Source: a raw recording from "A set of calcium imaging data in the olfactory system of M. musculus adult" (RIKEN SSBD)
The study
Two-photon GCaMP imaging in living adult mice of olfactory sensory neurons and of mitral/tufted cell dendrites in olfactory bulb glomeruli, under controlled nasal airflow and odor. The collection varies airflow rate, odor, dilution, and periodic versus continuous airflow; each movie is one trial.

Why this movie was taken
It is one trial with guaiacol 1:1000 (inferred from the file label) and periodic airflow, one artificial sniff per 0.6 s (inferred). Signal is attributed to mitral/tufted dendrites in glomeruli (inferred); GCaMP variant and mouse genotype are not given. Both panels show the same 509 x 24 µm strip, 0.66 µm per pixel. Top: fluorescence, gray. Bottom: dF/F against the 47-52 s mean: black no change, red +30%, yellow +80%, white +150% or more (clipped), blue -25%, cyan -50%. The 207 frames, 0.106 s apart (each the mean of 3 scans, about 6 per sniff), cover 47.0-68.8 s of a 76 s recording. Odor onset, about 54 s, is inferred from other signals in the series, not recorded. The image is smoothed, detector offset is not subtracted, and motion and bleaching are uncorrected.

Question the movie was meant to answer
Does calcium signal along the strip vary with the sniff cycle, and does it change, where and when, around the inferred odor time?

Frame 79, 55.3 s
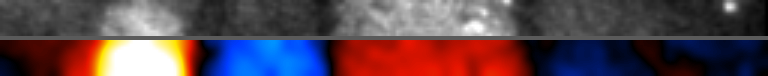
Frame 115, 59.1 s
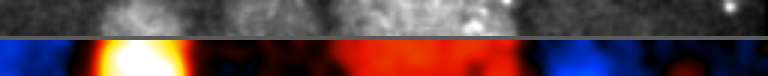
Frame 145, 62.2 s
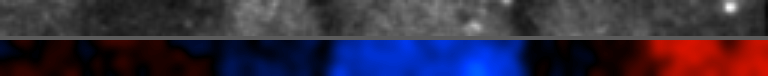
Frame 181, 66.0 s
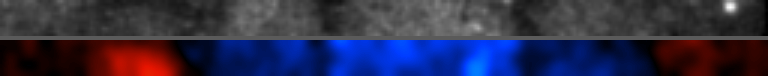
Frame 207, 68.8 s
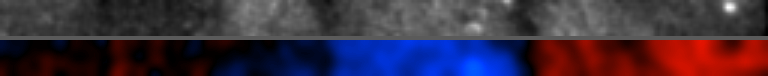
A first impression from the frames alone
Sniff-locked excitation falls nearly silent after the odor, then regrows over about eight sniffs. Seen: after the odor response collapses, the kymograph is nearly dark around 63-64 s. Once-per-sniff bands then return and strengthen, and are strongest over about 67-68.5 s, far above the weak pre-odor ripple. The notes measure peaks of about 5% growing to about 25%, with the early timing this glomerulus had during odor. Inference: odor that only washes out should give a monotonic decline, so a hidden variable must recover or be gained. Candidates are receptor neurons recovering from adaptation while a little guaiacol remains, airflow sensitization of the exposed receptor channel, or relief of a slow post-odor inhibition. A tissue-plane shift that seems to reverse over part of the same period is a competing cause, although it does not readily explain the early sniff phase.

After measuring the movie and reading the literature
Odor response fades, then partly returns
In 2 of 2 trials the glomerulus excited by guaiacol faded after the odor and then more than doubled its sniff-locked activity over about eight sniffs, but a late trickle of odor or a small shift in the imaged plane could not be ruled out.

The tests that would settle the cause cannot be run here: no odor record, blank trial, axial reference or data after 68.8 s. What follows is one glomerulus in 2 of 2 trials.

Artificial sniffs drive several glomeruli in this strip without odor. The guaiacol glomerulus carries only a weak pre-odor ripple, and about 80% of its variance is predicted by neighboring glomeruli. Guaiacol turns it into a strongly modulated structure with a phase near 160 deg. Its response collapses over about four sniffs after the smaller neighbor is released from suppression near 60.7 s, which I take as the odor's end.

Sniff peaks then fall to about 5% and climb to about 25% in the dF/F panel, with peaks correlated at 0.98 between trials. Sniff amplitude rises 2.24 and 2.19 times, and 28 of 28 and 25 of 28 tiles inside the glomerulus take part. The claim of silence must be narrowed. Once neighboring signal is removed, a sniff-locked excess of 16-19% remains at the minimum, in both trials, and its phase is earlier than the odor's before drifting toward it.

Sampling and averaging did not create this: a constant wave sampled at the same times gives flat peaks. Clipping is negligible in this glomerulus. The smaller neighbor and the leftmost region stay steady, though the large glomerulus gains 15-17% and one right-hand region gains 24% in one trial only. The strongest contrary measurement is slow image change. Brightness of a spot in the large glomerulus, a spot at the right edge and the far-right region track the regrowth with absolute correlations of 0.83-0.95. Lateral motion is at most about 0.3 µm, but axial motion cannot be measured. The right-hand spot ends near its pre-odor brightness while the glomerulus is about three times its pre-odor amplitude, so a returning plane cannot explain the late activity, yet it could exaggerate the dip.

My leading inference is lingering guaiacol with recovering responsiveness, about 40%. It is not strongly supported: odor peaks sag only about 10% during the pulse, and published habituation recovers over minutes. Late apparatus odor would repeat just as exactly, and signal outside this glomerulus weakly resembles the odor pattern. Airflow sensitization is untested.

The likely source could not be opened. The nearest paper opened reports small post-odor transients under artificial inhalation and blames incomplete clearance; another describes suppression of odor-excited glomeruli. The dip and doubling is what I did not find in print.

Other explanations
1. Late weak odor from the apparatus (leak, dead volume), about 28%. For: identical timing in 2 of 2 trials; late-minus-early change outside G correlates with the odor pattern (r = 0.58/0.78). Against: R1 does not follow in the main movie, neighboring columns are not independent, and pre-odor sniffs show no leak.
2. Plane shift or blood-volume change, about 15%, raised after a check. It could hide steady or falling activity and reveal it as the plane returns. For: bright-spot and R2 brightness track the regrowth (|r| 0.83-0.95, both trials), which partly meets the first reader's own refutation test. Against: the right spot ends near its pre-odor value, yet G is then about 3 times its pre-odor amplitude at another phase; S and L amplitudes stay within 7%; lateral shift is at most 0.3 µm; two slow trends over nine windows correlate easily, and the spot in B may itself be a cell.
3. Airflow sensitization of the exposed receptor channel, about 10%. For: growth with steady airflow response in S and L. Against: no odor-free test.
4. Circuit rebound without residual odor, about 6%. Relief alone should restore pre-odor size and phase, not exceed it.
5. Noise, clipping or sampling, about 1%. At most 0.04% of G pixels clip; a constant wave at the same sample times gives flat peaks of 76-81% and 71-76%.

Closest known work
Nearest opened: PMC6597857 (passages read): artificial inhalation, two-photon M/T imaging, small post-odor transients attributed to incomplete clearance. Same: weak inhalation-locked post-odor responses. Left as new: the dip and doubling over about eight sniffs.
- PMC13066794 (passages read): mouse M/T glomeruli show long OFF responses anticorrelated with ON, with ON glomeruli suppressed. Differs: here the ON glomerulus regains excitation.
- PMC4585128 (passages read): habituation after 30 s odor, peripheral, recovering by 6 min. Differs: time scale and new test pulses.
- PMC3578271 (passages read): OFF responses in about 2% of glomeruli. Differs: offset transients, not gradual return in an ON glomerulus.
- PMC3610170 (passages read): apparent offset responses from sniff bursts. Differs: regular artificial sniffs here.
- PMC5951802 (passages read): habituation during prolonged odor. Differs: about the odor period.
- PMC7378796 (passages read): sniff-locking; no regrowth in passages read.
- Patterson et al. 2013, PNAS odor afterimage: not opened; citation seen in a check.

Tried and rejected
- Phase cross-correlation returned exactly zero shifts, probably pinned by a fixed pattern; replaced by correlation with injected-shift controls. A check failed on a version error.
- Sampling beat or averaging of 3 scans: a constant wave does not grow.
- Neighbor spill: removing the neighbors' contribution leaves the doubling in both trials, but removes the 'silence'.
- General sniff strengthening: S and L steady; B up 15-17% in both trials and R1 up 24% in one, against 120% in G.
- Duplicate trial: trial 71 traces differ.
- Not rejected: plane shift and late odor.
- My first draft's phrase about nine control movies was wrong: only one other movie was offered.

